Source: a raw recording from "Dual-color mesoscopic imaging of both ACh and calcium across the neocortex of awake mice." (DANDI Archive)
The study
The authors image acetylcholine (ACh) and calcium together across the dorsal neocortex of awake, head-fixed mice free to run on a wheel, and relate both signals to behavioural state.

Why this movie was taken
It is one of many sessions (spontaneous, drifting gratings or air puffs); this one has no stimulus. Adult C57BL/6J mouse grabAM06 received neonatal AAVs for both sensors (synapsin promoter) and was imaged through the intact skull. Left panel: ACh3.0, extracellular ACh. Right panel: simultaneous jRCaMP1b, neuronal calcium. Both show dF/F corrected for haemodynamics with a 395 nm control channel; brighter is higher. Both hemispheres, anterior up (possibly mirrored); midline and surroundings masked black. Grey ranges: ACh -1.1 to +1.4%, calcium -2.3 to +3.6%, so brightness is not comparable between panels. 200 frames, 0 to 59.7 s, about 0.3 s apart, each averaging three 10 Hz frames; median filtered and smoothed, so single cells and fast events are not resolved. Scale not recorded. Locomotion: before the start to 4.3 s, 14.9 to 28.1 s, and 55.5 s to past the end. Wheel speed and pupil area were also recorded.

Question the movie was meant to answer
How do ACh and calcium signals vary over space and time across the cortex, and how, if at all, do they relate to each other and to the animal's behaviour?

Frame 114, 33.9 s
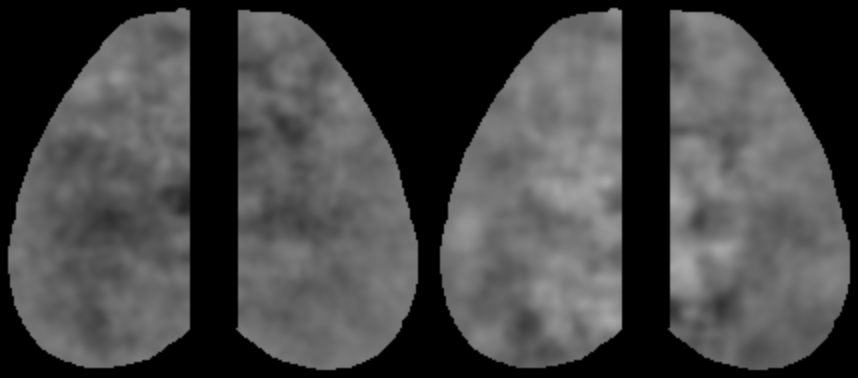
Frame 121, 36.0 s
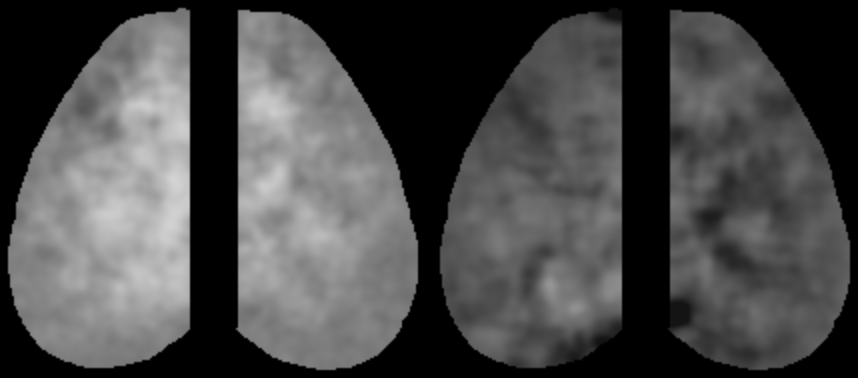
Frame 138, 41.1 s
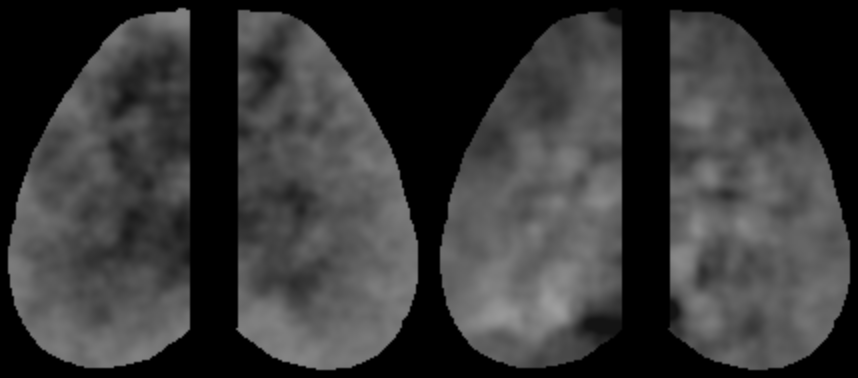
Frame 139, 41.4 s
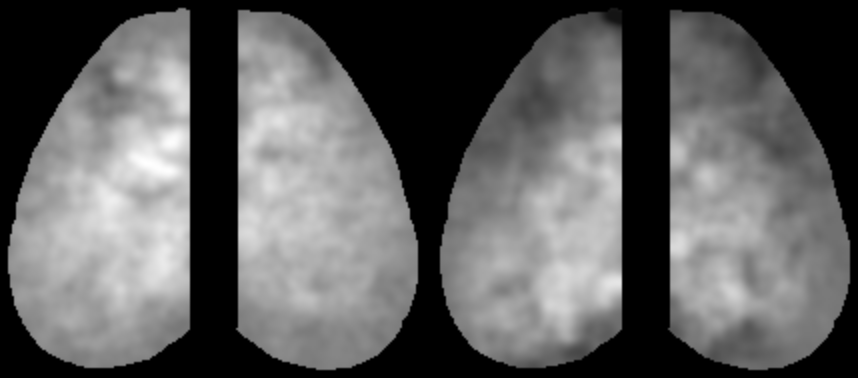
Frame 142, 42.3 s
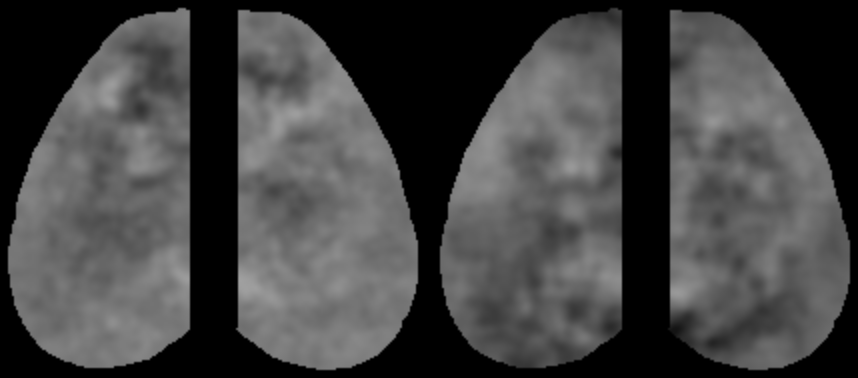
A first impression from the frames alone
ACh release appears to switch between a frontal-led mode and a mode that excludes frontal cortex. Seen: up to about 33 s most strong ACh rises favour frontal or anterolateral cortex (4.5-6.6, 22.8, 31.8-32.4 s). From about 44 to 56 s the somatomotor-to-posterior cortex pulses while frontal cortex stays dark (48.3, 51.0, 52.8, 54.3, 56.1 s). Frontal preference returns within about 1.5 s of the last surge (56.4 to 57.9 s). Per the notes, the pupil shrinks over the same period. Inference: arousal may select which basal forebrain subset dominates, so ACh would change topography as well as amount. A slow regional blood-volume drift could mimic the frontal deficit, although the reversal at 56.4 s is fast.

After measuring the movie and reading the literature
Frontal acetylcholine sinks at rest but keeps pulsing
As one mouse's pupil shrank during rest, the baseline acetylcholine signal in its frontal cortex fell below that of the rest of the cortex, yet the frontal signal still rose with all seven pulses detected further back, so it was lowered rather than switched off.

The control-channel images, facial motion, full sessions and basal forebrain recordings that would decide the cause are not available here. What follows is about pattern, not mechanism.

The first reader saw frontal cortex go dark while the rest pulsed with acetylcholine, and proposed that arousal selects between two release modes, one of which leaves frontal cortex out. The darkening is real. Between 44 and 55 s, with the pupil small, frontal ACh averaged -0.42% against -0.04% elsewhere on both sides, in a compact patch. It recovered within about 1.5 s as running resumed.

The exclusion is not supported. A pulse that starts low still looks dark on a fixed grey scale. Counting only pulses detected in the back half of cortex, frontal ACh rose in 7 of 7 during that period, and most strongly at 46.5 s, in the middle of the supposed frontal-free mode. Across six movies from three mice it rose in 64 of 73 resting pulses; 31 exceeded random frames individually, and the mean did in five of six movies. Nine pulses lacked a frontal rise, one clearly in mouse grabAM08, so frontal participation is usual, not universal. My earlier detector used frontal signal and had hidden this.

The better description is a slow frontal level under brief, mostly shared pulses. At rest the frontal level followed pupil (0.85) and the remaining cortex did not (0.04). The direction repeats in four of five other movies, one with little rest, and reverses in the air-puff movie. In two movies the whole cortex follows pupil alike, and time-shifted traces match the main movie's link in 4 of 19 cases. Late pulses were weighted further back, but with the unbiased detector that weighting followed pupil significantly in none of five movies.

Two optical explanations remain. Residual blood-volume signal could supply the slow deficit: frontal calcium also sank, with slow correlation 0.84, though without the focal patch. Scattered light could supply part of the late frontal pulses: the far-front link to posterior cortex disappears once the neighbouring strip is removed, though scatter cannot explain the frontal-led pulse.

The record already reports dynamic, heterogeneous ACh patterns with arousal; the paper could not be opened. The nearest paper read, a photometry preprint, finds movement-aligned ACh in auditory, visual and prefrontal cortex, larger in prefrontal than auditory. What remains new is small: in one minute of one mouse, the frontal level sank while frontal pulses continued. The useful lesson is to measure pulses from their own baseline before calling a region silent.

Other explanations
1. Residual slow haemodynamics or uneven 395 nm correction (about 25% as main cause of the slow deficit).
For: frontal calcium falls too (-0.71); patch slow ACh-calcium r 0.84, fast 0.54; frontal-minus-rest indices of the two channels correlate 0.80 here; corrected channels share one reference; occlusion varies over cortex.
Against: the ACh patch is focal (-0.62 vs -0.31 around it), calcium is not (-0.65 vs -0.60), within-frontal map r 0.10; the index correlation is -0.45 to -0.02 in the other five movies; recovery takes about 1.5 s. The decisive test cannot be run.

2. Late frontal pulses are scattered light or smoothing from neighbouring cortex (about 10%).
For: far-front vs posterior r 0.49 falls to -0.37 once the strip behind frontal cortex is regressed out.
Against: that strip may carry the same true signal; ACh SD at 44-55 s has its own frontal maximum; the 46.5 s pulse is larger in front.

3. Switch between basal forebrain subsets, the first reader's idea (about 5%).
For: two Gaussians preferred by BIC in 5 of 6 movies, and bimodality coefficient above 0.555 in 2 of 6 (118: 0.61, 113: 0.65), main 0.48. With the biased detector pulse topography followed pupil in main and 113 (p about 0.03) and nearly in 131 (0.054); partial correlation on time in main is 0.73.
Against: with the posterior detector none of 5 testable movies is significant (main 0.21, p=0.43; 127 -0.54; 118 0.40; 131 0.56; 113 0.18); frontal rises in 7 of 7 pulses of the supposed frontal-free mode; BIC is inflated by autocorrelation. No basal forebrain data.

4. Locally stronger sensor expression or slower clearance in frontal cortex: compatible with the best explanation, untested. ACh SD peaks frontally in five of six movies, not 131.

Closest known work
Nearest opened: PMC13251989 (Chambers 2026 preprint; passages). Photometry in auditory, visual and prefrontal cortex: spontaneous ACh follows pupil and face movement in all, and facial-movement-aligned ACh is larger in prefrontal than auditory cortex; 405 nm and GFP controls lacked the response. Same: shared signal with frontal emphasis. Differs: fibres, no map, no level-versus-pulse split in the passages read. Left as new: only that, in one minute of one mouse, a compact frontal level sank while frontal pulses continued.

PMC10661869 (source; could not open): same recordings, heterogeneous state-dependent ACh per the record.

PMC10238096 (passages): distant cholinergic axons share a behavioural-state signal plus heterogeneity; warns that decorrelation in movement may be a reporter limit. Axonal calcium, not ACh.

PMC5289927 (passages): tonic prefrontal ACh follows arousal separately from phasic release; electrodes, phasic only in a task.

PMC12119086 (passages): haemodynamic contamination of GRAB-ACh3.0, varying by area.

PMC5105162 (not opened; abstract opening): sustained cholinergic axon activity in long pupil dilations.

PMC8654357 (not opened; abstract opening): rostral and caudal cholinergic neurons differ in learning; makes subsets plausible, not shown here.

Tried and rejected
- Detecting pulses with a trace that included frontal signal: biased; replaced by a posterior-only detector with a random-frame null. This removed the claim that frontal joins every pulse and the significant topography-pupil correlations.
- Late-pulse average without the 46.5 s pulse: selective; redone with it.
- First patch mask included edge pixels; eroded and repeated with the same result.
- Absolute grey as a test of participation: a pulse on a low baseline still looks dark.
- Mixture models as proof of modes: frames are autocorrelated.
- Pre-pulse index as predictor of topography: 0.04 in main, -0.57 in 118, partly built in.
- Projection, averaging, excerpting: 0.3 s averaging hides which region leads; 2 px smoothing and skull blur can spread pulses into frontal pixels; a one-minute excerpt with one pupil decline cannot separate pupil from time, and zero is the authors' dF/F baseline rather than an absolute ACh level. None makes a focal bilateral ACh patch by itself.

